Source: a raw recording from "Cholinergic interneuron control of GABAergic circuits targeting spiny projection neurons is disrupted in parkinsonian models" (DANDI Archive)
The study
The authors ask how striatal cholinergic interneurons control GABAergic circuits that target spiny projection neurons, comparing healthy mice with mouse models of Parkinson's disease.

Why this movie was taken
It is one of many repeated trials imaging electrically evoked acetylcholine release in control and model mice, and was not chosen for what it shows. It is a control male C57BL/6 mouse (mouse 3, slice 2, field 1, trial 1), in a live 280 µm sagittal slice. Two-photon imaging (920 nm) shows striatum with GRAB-ACh3.0, a membrane sensor that brightens when it binds extracellular acetylcholine. Left: fluorescence, fixed contrast. Right: dF/F against the 3 s before the pulse, from -20% (black) to +150% (white). The field is a disc 50 µm across, 0.13 µm per displayed pixel; black corners and central dot are unscanned. The clip runs 0 to 8.836 s, 173 frames, about 0.05 s apart. One electrical pulse, from a bipolar electrode outside the field, is logged at 4.95 s. The caption names no drug. Frames are smoothed in space and over three frames in time, so onsets blur slightly; fine flicker is photon noise. Motion and bleaching are uncorrected.

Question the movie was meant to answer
Does the sensor signal change around a single electrical pulse in control striatum, and if so when, where and for how long?

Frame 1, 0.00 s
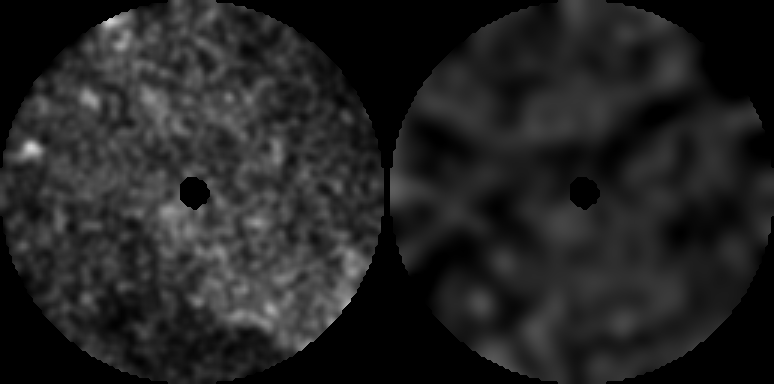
The field is a small patch of striatal neuropil, where axons of cholinergic interneurons intermingle with spiny projection neuron dendrites, GABAergic interneuron processes and dopamine axons. Cholinergic interneurons are sparse, but their axons branch so densely that a 50 µm disc should contain many release sites. From other slice work, these cells fire spontaneously, and acetylcholinesterase rapidly breaks down what they release. That acetylcholine acts on muscarinic receptors and on nicotinic receptors, including those on GABAergic interneurons, through which it can inhibit projection neurons. The pulse at 4.95 s should excite local axons, including cholinergic ones, and test how much acetylcholine a synchronous volley releases and how fast the signal clears.

At this moment the tissue is unstimulated. GRAB-ACh3.0 gives a dim, grainy signal across the neuropil, as expected for sensor spread over many fine membranes; the darker patch at one edge is probably a soma or fibre bundle with little sensor membrane. Resting brightness mixes sensor abundance with any bound acetylcholine, so it cannot by itself reveal tonic release. The dF/F map stays near baseline, and its faint mottling is mostly what photon noise would give, so I see no convincing release event yet.

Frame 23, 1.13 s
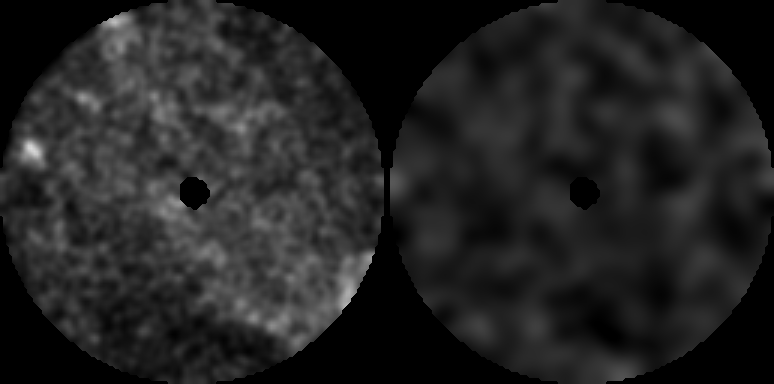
The striatal neuropil stays at rest through the first second, and its cholinergic axons produce no release that GRAB-ACh3.0 resolves. The field as a whole dims slightly, from about 4-5% above the later baseline in the first third of a second to about 2% by the end, evenly and without any site leading. Slight bleaching or settling of the dye under the laser would do this more simply than a fall in ambient acetylcholine. The dF/F mottling rearranges from frame to frame without any patch spreading, as photon noise would. The brightest spots and the dark region keep their places, so the tissue is not drifting and later changes can be compared at the same sites.

This quiet does not mean the cholinergic axons are silent. In other slice work these interneurons fire at a few spikes per second, but not in step, and each spike releases from only a fraction of sites. Such scattered release probably disperses and is broken down before enough sensor is bound to stand out from the noise. A steady tonic level would also be hidden, because dF/F reports only change. What the interval does exclude is a large, synchronous spontaneous release across the field.

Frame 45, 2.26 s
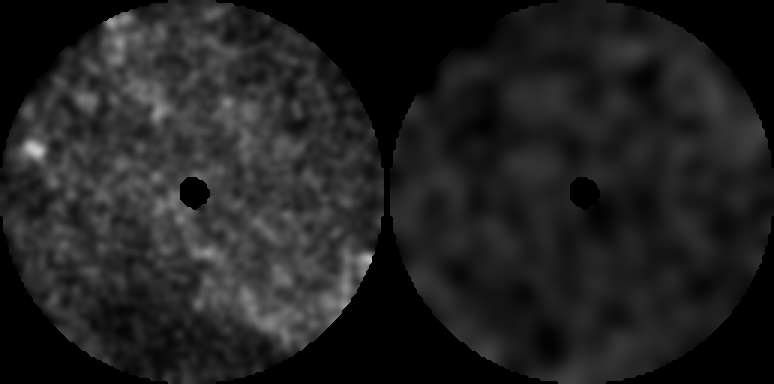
The striatal neuropil is still at rest, and the cholinergic axons produce no release that GRAB-ACh3.0 can resolve. Over this second the faint dF/F patches appear in different places, and none lasts or grows outward from a site as a local puff of acetylcholine should. The brightest spot and the dark region hold their positions, so the tissue is stable.

With more than two seconds now quiet, a spontaneous synchronous burst among local cholinergic interneurons, which in other slice work can occur through shared input, has not happened here. The whole field has lost roughly 3-4% of its brightness since the first half second, and the loss is slowing. It is proportional to resting brightness, which suits mild bleaching better than falling acetylcholine. The drift is far slower than an evoked response should be. A field-wide rise time-locked to the coming pulse would therefore be hard to attribute to ongoing fluctuation, although single-site, single-spike release could still be hidden in the noise.

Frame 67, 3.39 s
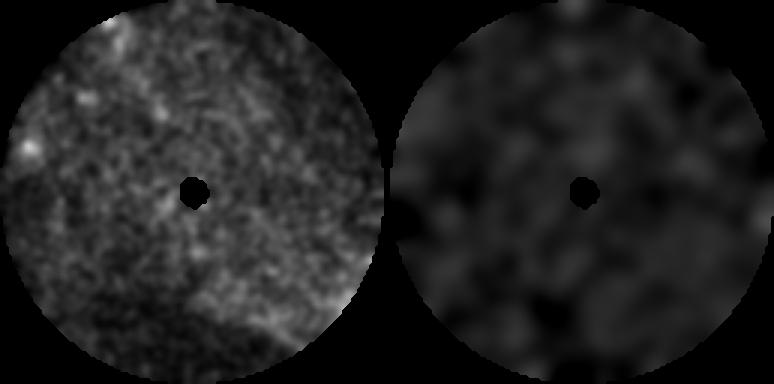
The striatal neuropil remains at rest, and its cholinergic axons still produce no release that GRAB-ACh3.0 can resolve. The strongest candidate, a faintly raised dF/F patch at the edge of the field at 2.57-2.62 s, has gone by 2.83 s and neither spreads nor returns. It lies over dim neuropil, where the noise is largest, and is no bigger than fluctuations elsewhere along the rim, so I would not call it a release event. A brief puff from a few varicosities could look similar, but one trial cannot separate the two.

The dF/F reference is the 3 s before the pulse, so it begins near 1.95 s, and this interval lies inside it. The slow dimming of the opening seconds has nearly levelled off: the field now drifts by only about 1% over the second. A slow change in ambient acetylcholine larger than that is therefore not visible, unless it is offset by bleaching.

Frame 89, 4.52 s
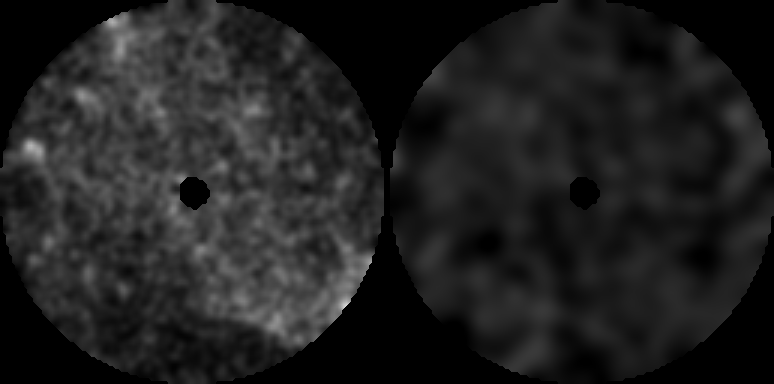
The striatal neuropil is still at rest 0.43 s before the pulse, and its cholinergic axons have produced no release that GRAB-ACh3.0 resolves. A faint ring and a small raised dF/F spot at 4.16 s are both gone by 4.32 s. They are about as weak as the mottling elsewhere, so I read them as noise. A puff at a few varicosities could also fade within a couple of tenths of a second, so their brevity alone does not rule out release.

This interval lies within the dF/F reference period, so an average near zero is partly built in. The absence of any lasting, field-wide rise or fall is more informative: the cholinergic network shows no synchronous burst or pause that could be mistaken for an evoked response. The brightest spots and the dark region also keep their places, so the volley will be tested on the same membranes.

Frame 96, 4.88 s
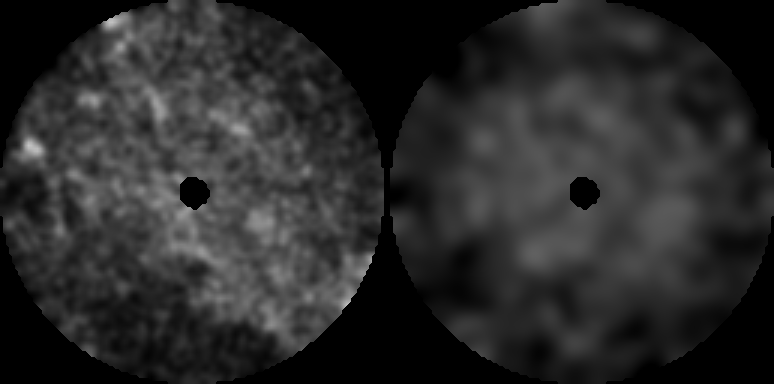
The cholinergic axons were probably still quiet when this frame was scanned, and the rise shown here is the leading edge of the response to the pulse, blurred backward. GRAB-ACh3.0 stays within its noise through 4.83 s, then at 4.88 s rises together across the central neuropil, to about +25-30% dF/F. A weak patch in dim neuropil peaks at 4.67 s and is gone by 4.83 s, so it was no precursor.

The rise precedes the logged pulse by about 0.07 s, but three-frame smoothing gives this frame a quarter share of the next one, which spans the pulse. A full-sized response of roughly +100% in that next frame would by itself produce what is seen here. I therefore read it as evoked release, not anticipation; a coincidental spontaneous burst is less likely after this long quiet period.

The quiet rim may not be biological either. The rise is roughly concentric with the unscanned dot, so a spiral scan running inward could have sampled the rim before the pulse and the centre after it. If so, release is not necessarily confined to the centre.

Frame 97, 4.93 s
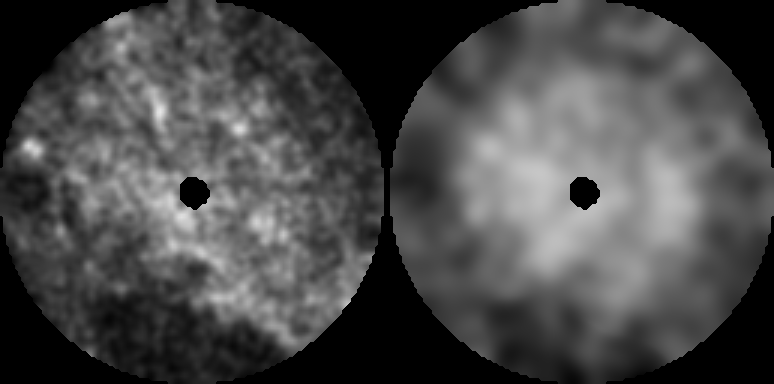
The cholinergic axons are now releasing acetylcholine throughout the sampled neuropil. GRAB-ACh3.0 climbs within one frame from roughly +30% to +80-100% dF/F around the centre, and the neuropil also visibly brightens in raw fluorescence. A spike volley should open presynaptic calcium channels and fuse vesicles within milliseconds, so much of this climb probably reflects sensor activation and temporal smoothing rather than continuing release.

The rim has begun to rise too, to very roughly +20-40%, resembling the centre one frame earlier. That supports the inward-scan explanation. Acetylcholine spreading outward from a central source is less likely, because the electrode lies outside the field and diffusion, limited by acetylcholinesterase, should not cover this distance so fast.

Patches beside and below the centre are strongest, partly where the signal was raised at 4.88 s. They may mark denser varicosities, but these frames share smoothed data, so the overlap is not independent evidence.

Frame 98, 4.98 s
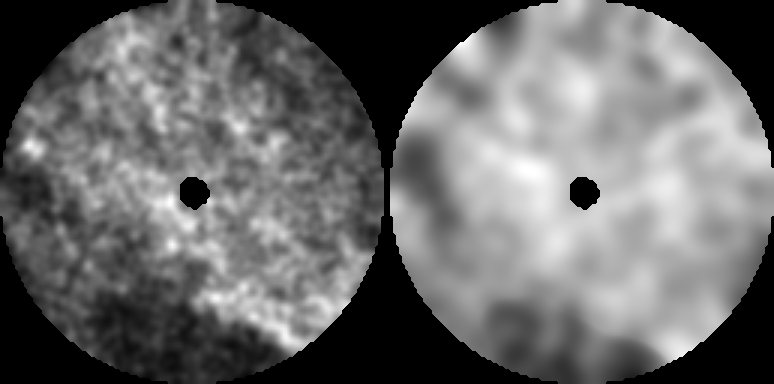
Acetylcholine has now reached the sensor across nearly all the sampled neuropil. In one frame the rim climbs from roughly +25-30% to about +80% dF/F on average, while the centre gains less, reaching around +115%. The outer neuropil is thus catching up, which strengthens the reading that scan order delayed it. Widespread, near-simultaneous release is what densely interwoven cholinergic axons should give when one pulse recruits many of them. The centre's slower gain suggests the rise is nearing its peak, though smoothing still blurs this.

The response is weak, roughly +35-45%, in the sensor-poor region. A soma or fibre bundle there would hold few release sites, but unresponsive background light would also dilute dF/F, so less acetylcholine is not proven. The weakest relative responses, only about +25-30%, come from the brightest resting spots near the rim. They also gain less absolute brightness than the neuropil around them, so much of their resting light is probably not working surface sensor; autofluorescent granules or sensor held inside a cell would fit. The neuropil bordering the sensor-poor region brightens strongly. Of the earlier hot patches, those flanking the centre remain strong while others have shifted, so only some may mark denser varicosities.

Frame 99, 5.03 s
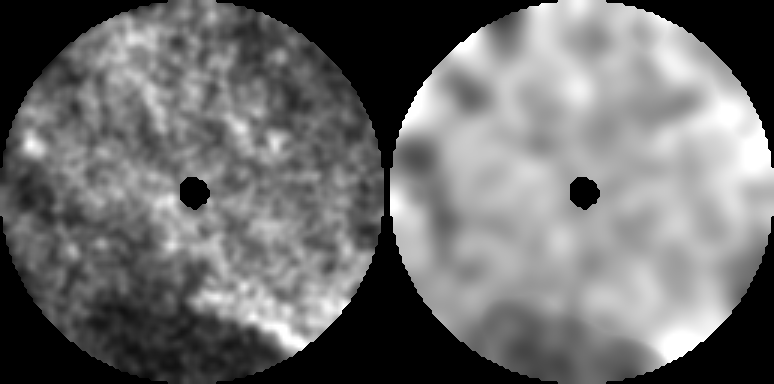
The evoked response is turning over: central neuropil has passed its peak while the rim is just reaching its own. Around the centre GRAB-ACh3.0 slips from about +115% to about +95% dF/F, while the outer neuropil climbs to about +95% on average and two or three rim stretches reach the +150% display limit.

A single volley should stop releasing within milliseconds, so the central fall fits transmitter being removed while the sensor unbinds. In a model of striatal release, diffusion dominates the first moments near a release site and acetylcholinesterase shapes the slower, more distant signal (PMC8878708); the trace cannot separate these from unbinding.

The rim again trails the centre by about a frame, as inward scanning predicts, so I would not read this as a wave. The strongest rim stretches are not all alike. One lies over dim neuropil, where a low baseline inflates dF/F. The neuropil bordering the sensor-poor region gains about twice the field's average rise in absolute brightness, so its response is truly strong, from more release or more sensor. The sensor-poor region and the brightest resting spots remain weakest.

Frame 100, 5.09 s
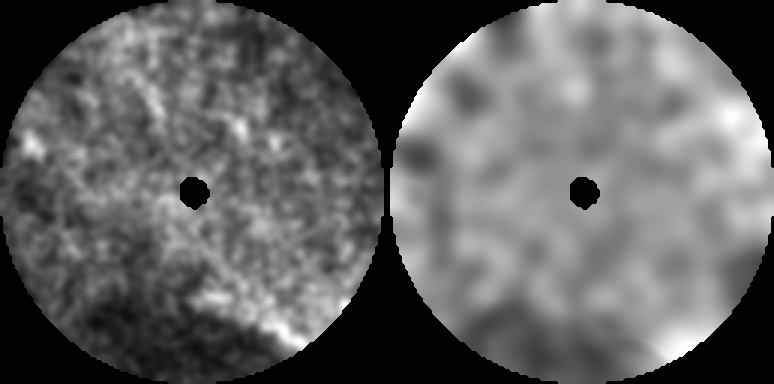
The acetylcholine response has turned over and is now declining through most of the neuropil. Around the centre GRAB-ACh3.0 falls from about +95% to about +77% dF/F. Much of the rim also dims, so the central fall at 5.03 s was the start of a general decline. The loss per frame is smaller than the steepest gain during the rise, as expected for a brief release followed by slower clearance and sensor unbinding. Because the sensor must let go before it dims, free acetylcholine may already have fallen further than the signal suggests.

No new patch grows while the rest fades, which gives no sign of a second release wave. In other work, muscarinic autoreceptors restrain further release from cholinergic terminals, but this movie cannot separate that from the volley simply ending.

Some rim stretches, including neuropil bordering the sensor-poor region, remain near the display limit. Later scanning, shared smoothing and display clipping could explain this without slower local clearance.

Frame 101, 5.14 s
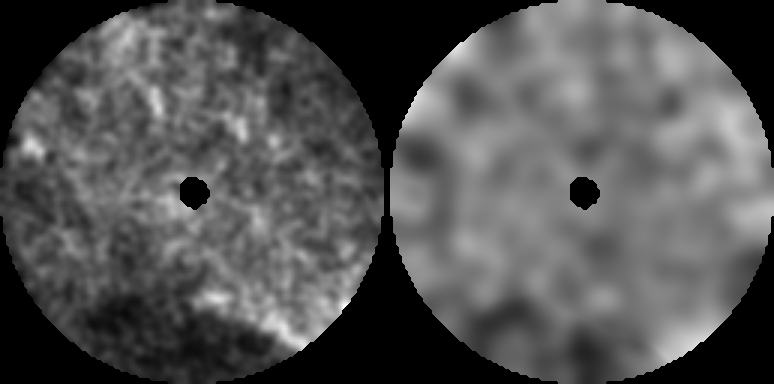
Striatal neuropil is still clearing acetylcholine, and the decline now includes the rim. Around the centre, GRAB-ACh3.0 falls from about +77% to about +60% dF/F, near half its peak only about 0.16 s after that peak. Rim stretches that had sat near the display limit drop to roughly +95-105%. The rim therefore follows the centre down as it followed it up, which weakens the case for slower clearance there, although the neuropil bordering the sensor-poor region and another rim stretch remain highest.

The fall sets only an upper limit on how long free acetylcholine lasts, because sensor unbinding is included in it. Enzymatic breakdown probably contributes: in other striatal slices, a drug that inhibits acetylcholinesterase lengthens the decay of the evoked signal from this same sensor without raising the single-pulse peak (PMC13449880). Diffusion away from release sites should act at the same time, and the trace cannot weigh the two.

No patch rises persistently against the decline, so there is still no sign of renewed release.

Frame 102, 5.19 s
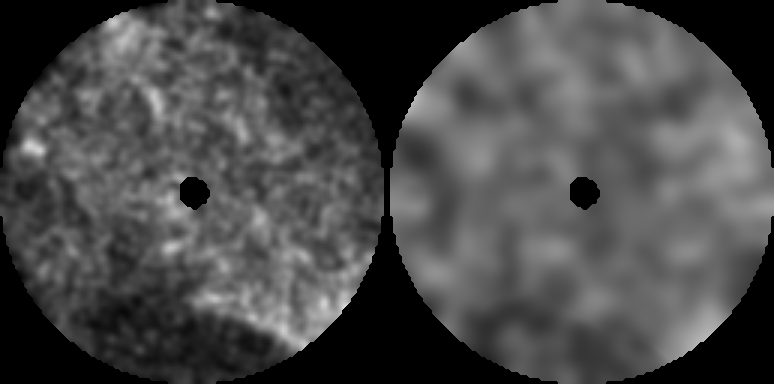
Acetylcholine is still being cleared across the striatal neuropil, with no sign of a plateau. Around the centre GRAB-ACh3.0 falls from roughly +50-75% to about +35-55% dF/F, and the brightest rim stretches reach only about +80-100%. Since its peak, the centre has lost very roughly a fifth of its signal per frame, as a single decay lasting a few tenths of a second would. That fits one brief release followed by acetylcholinesterase breakdown and sensor unbinding, and argues against continuing release large enough to hold the signal up.

The stronger rim patches mostly fade in place rather than spreading into neighbouring neuropil, so transmitter is probably being removed locally at many sites, although smoothing would hide movement over short distances. The neuropil bordering the sensor-poor region is still among the highest, consistent with its higher starting level. Nicotinic receptors on GABAergic interneurons would respond within milliseconds, so any fast inhibition of projection neurons should have begun well before this tail.

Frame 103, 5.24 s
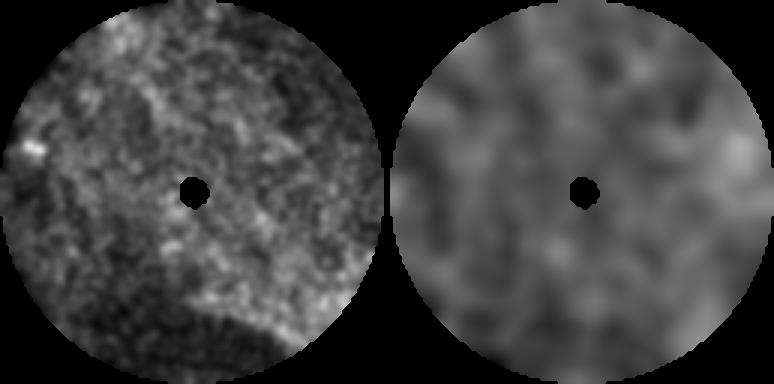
The striatal neuropil is still clearing acetylcholine, but the decline is slowing in absolute terms. Around the centre GRAB-ACh3.0 slips from roughly +35-55% to about +25-45% dF/F, a smaller step than those just after the peak. That is what first-order removal and sensor unbinding should give, with less bound sensor left to lose each frame. The centre has lost about two-thirds of its peak in roughly 0.26 s.

The neuropil bordering the sensor-poor region also fades, to about +70%, so its long-lasting brightness mainly reflected a high start. A separate rim stretch now stands out at around +80%, changing little over this frame. Slower local clearance or continued release is possible, but a one-frame hold at the edge is within the noise. The lowest values, about +10-20%, lie on the brightest resting spots, one of them beside the smaller dark patch. They responded weakly throughout, so these low values do not show faster clearance.

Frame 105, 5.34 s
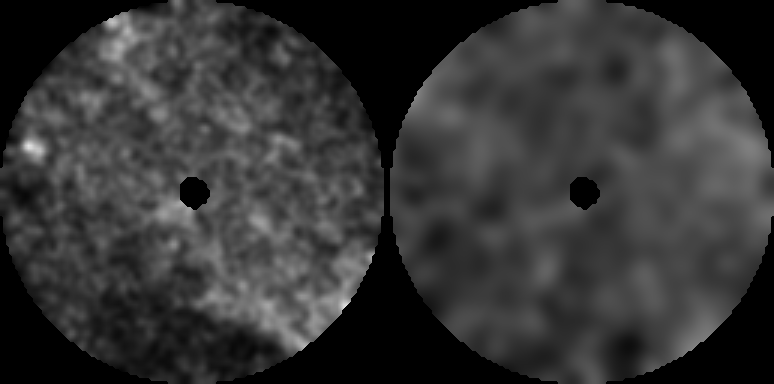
The striatal neuropil has cleared most of the acetylcholine signal but is not yet back to rest. Around the centre, GRAB-ACh3.0 falls from about +25-45% to roughly +15-30% dF/F over two frames, still above the pre-pulse mottling, while a few small patches away from the centre are already near baseline. With about four-fifths of the central peak gone some 0.36 s later, the time course still fits a single decay, with no clear slow component yet.

The rim stretch that stood out at 5.24 s stays bright at 5.29 s, then drops to about +50-60% by 5.34 s. It is now falling like the rest, but it still holds about twice the field average, so slower clearance or a little continued release there remains open. Its dim baseline and edge noise make the size uncertain. The neuropil bordering the sensor-poor region also keeps fading, to around +45%.

No site re-brightens persistently, so a rebound burst of cholinergic interneurons large enough to detect has not occurred so far.

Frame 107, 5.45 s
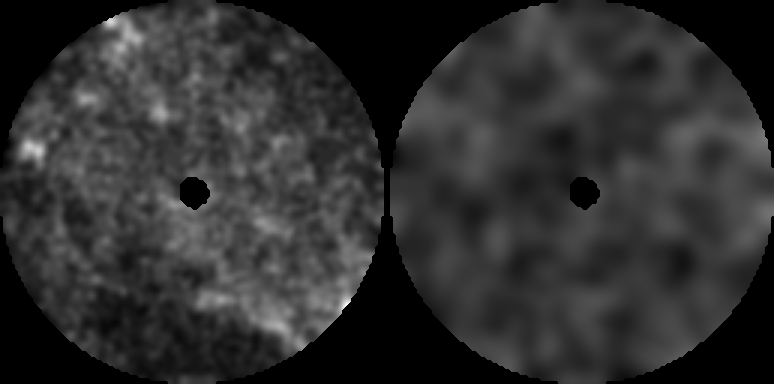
Acetylcholine clearance is well advanced across most of the striatal neuropil. Around the centre GRAB-ACh3.0 slips from roughly +15-30% to about +5-20% dF/F, and more small patches touch baseline, so the residual signal is becoming hard to separate from photon noise at single sites. The average across the field is still about +17%, roughly a sixth of its peak, so some sensor remains bound about half a second after the pulse.

The slow rim stretch holds the most signal, staying near +45-50% while the field around it falls by a third. A patch within it brightens a little at 5.39 s and then softens by 5.45 s; that bump is within the noise of dim neuropil, so it is not evidence of renewed release. A higher peak accounts for part of this remainder, and slightly slower clearance there could account for the rest. The neuropil bordering the sensor-poor region has dropped to roughly +20-30% and no longer stands apart, which further supports its earlier brightness being a high start rather than prolonged local release.

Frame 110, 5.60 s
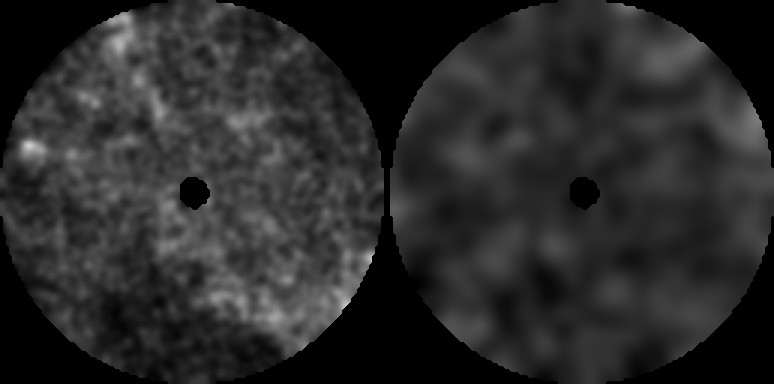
Acetylcholine clearance is slowing into a weak tail across the striatal neuropil, about 0.65 s after the pulse. Around the centre GRAB-ACh3.0 slips from about +5-20% to roughly 0-15% dF/F, and single sites are hard to tell from pre-pulse mottling, but the field average is still about +10%, roughly ten times its own noise. The average now loses only about an eighth of itself per frame instead of the earlier fifth, so one decay no longer describes it. Acetylcholine lingering at low level, dispersed from many release sites, or slow unbinding of part of the sensor would both give this.

The rim stretch that was slow from 5.24 s remains the most raised, at about +35-45%, with fluctuating patches inside it reaching +45-55%. Because it has not returned to baseline in between, slower local loss of the signal explains it more simply than a new release. A few varicosities releasing again, as resumed interneuron firing could cause, would look similar, and its dim baseline makes the size uncertain.

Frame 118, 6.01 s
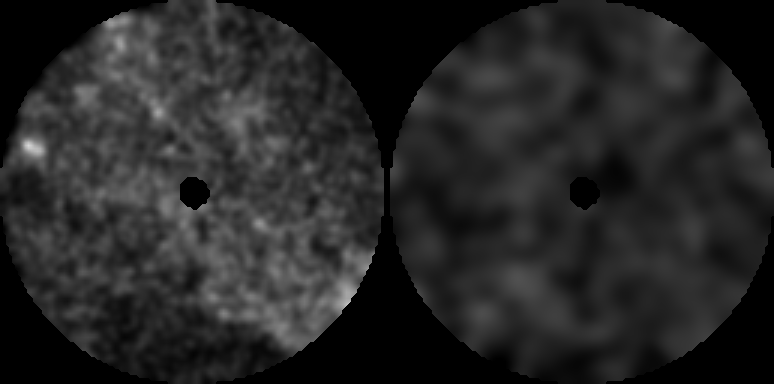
The striatal neuropil is close to rest about 1.06 s after the pulse, but a small acetylcholine signal persists across the field. Most single sites look like pre-pulse mottling, yet the field average is still about +6% dF/F, far above its frame-to-frame noise, and falls only slowly from +10% over this interval. The single decay that described the first half second would have left about 1-2% by now. A focus shift or a change in laser power should raise all structures alike, but the brightest, weakly responding spots are back at baseline, so a little sensor is probably still bound. A dip beside the centre at 6.01 s is a brief fluctuation, not evidence of a cholinergic pause.

The slow rim stretch stays the most raised, with a patch at the very edge near +40-55% through 5.86 s that fades to about +20-25% by 6.01 s. This outlasts three-frame smoothing and is well beyond that stretch's usual noise. Slower local clearance or a few varicosities releasing again are both possible. The tissue has not shifted sideways measurably, though a small change of focus cannot be excluded. The patch does not spread, so any release stayed local.

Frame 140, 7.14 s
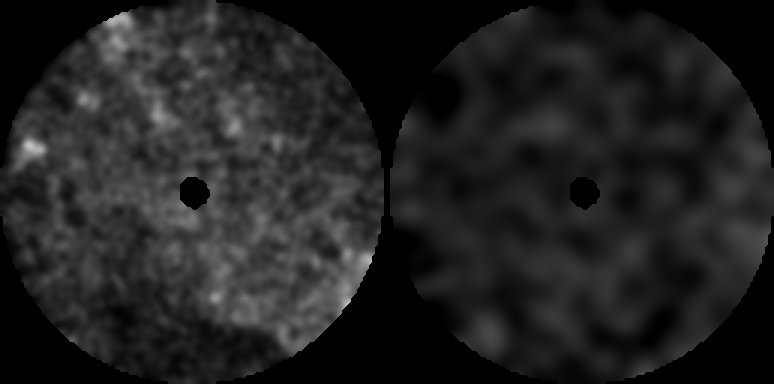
The weak acetylcholine tail dies away and the striatal neuropil reaches rest. GRAB-ACh3.0 averages about +6% dF/F until 6.1 s, about +3% by 6.3 s and about +1% by 6.6 s, then fluctuates around its pre-pulse level from about 6.7 s. The evoked response was therefore a single transient, mostly over within half a second but with a faint field-wide remainder lasting about 1.5 s. No second field-wide release follows. Receptor signalling downstream, especially through muscarinic receptors, could outlast it unseen.

Weak patches on opposite flanks at 6.37-6.42 s, roughly +25-45%, are gone by 6.58 s. Small spots recur near the dim rim by the sensor-poor region, but they shift position, as noise over a low baseline would; occasional release from a few varicosities cannot be excluded. The slow rim stretch does not persist as a lasting source.

A local dip at the edge at 7.14 s lies over neuropil already low in the preceding frames and is no evidence of a cholinergic pause. The brightest spots keep their places and nearly their brightness, which argues against lasting tissue damage or strong bleaching.

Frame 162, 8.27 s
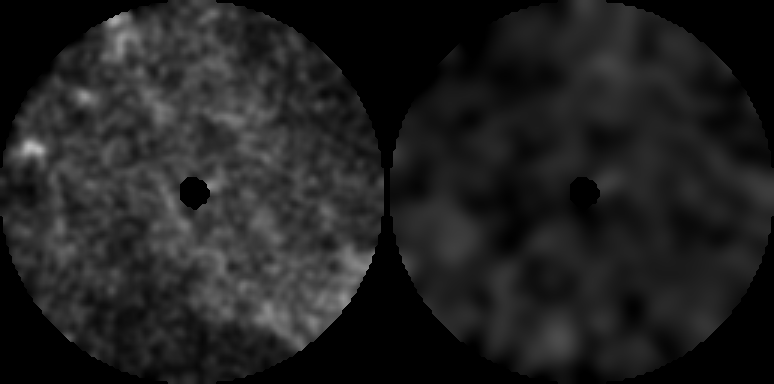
The striatal neuropil remains at rest from 2.2 to 3.3 s after the pulse, with no delayed or second field-wide acetylcholine release. GRAB-ACh3.0 stays near 0% dF/F on average, and its mottling rearranges between frames. A small rim patch at 7.50 s, very roughly +40%, is gone by 7.71 s, and a nearby dip at 7.35 s is just as short-lived, so neither is convincing release or a local pause.

The neuropil bordering the sensor-poor region, among the strongest responders, shows no lasting residue. Release and clearance thus seem to have left resting acetylcholine, as far as this sensor resolves it, where it began, though a shift of a few percent could be hidden or offset by bleaching.

A recovered baseline does not mean recovered terminals. In other work, vesicle depletion and muscarinic autoreceptors can weaken a second response for seconds; only another pulse would test that here.

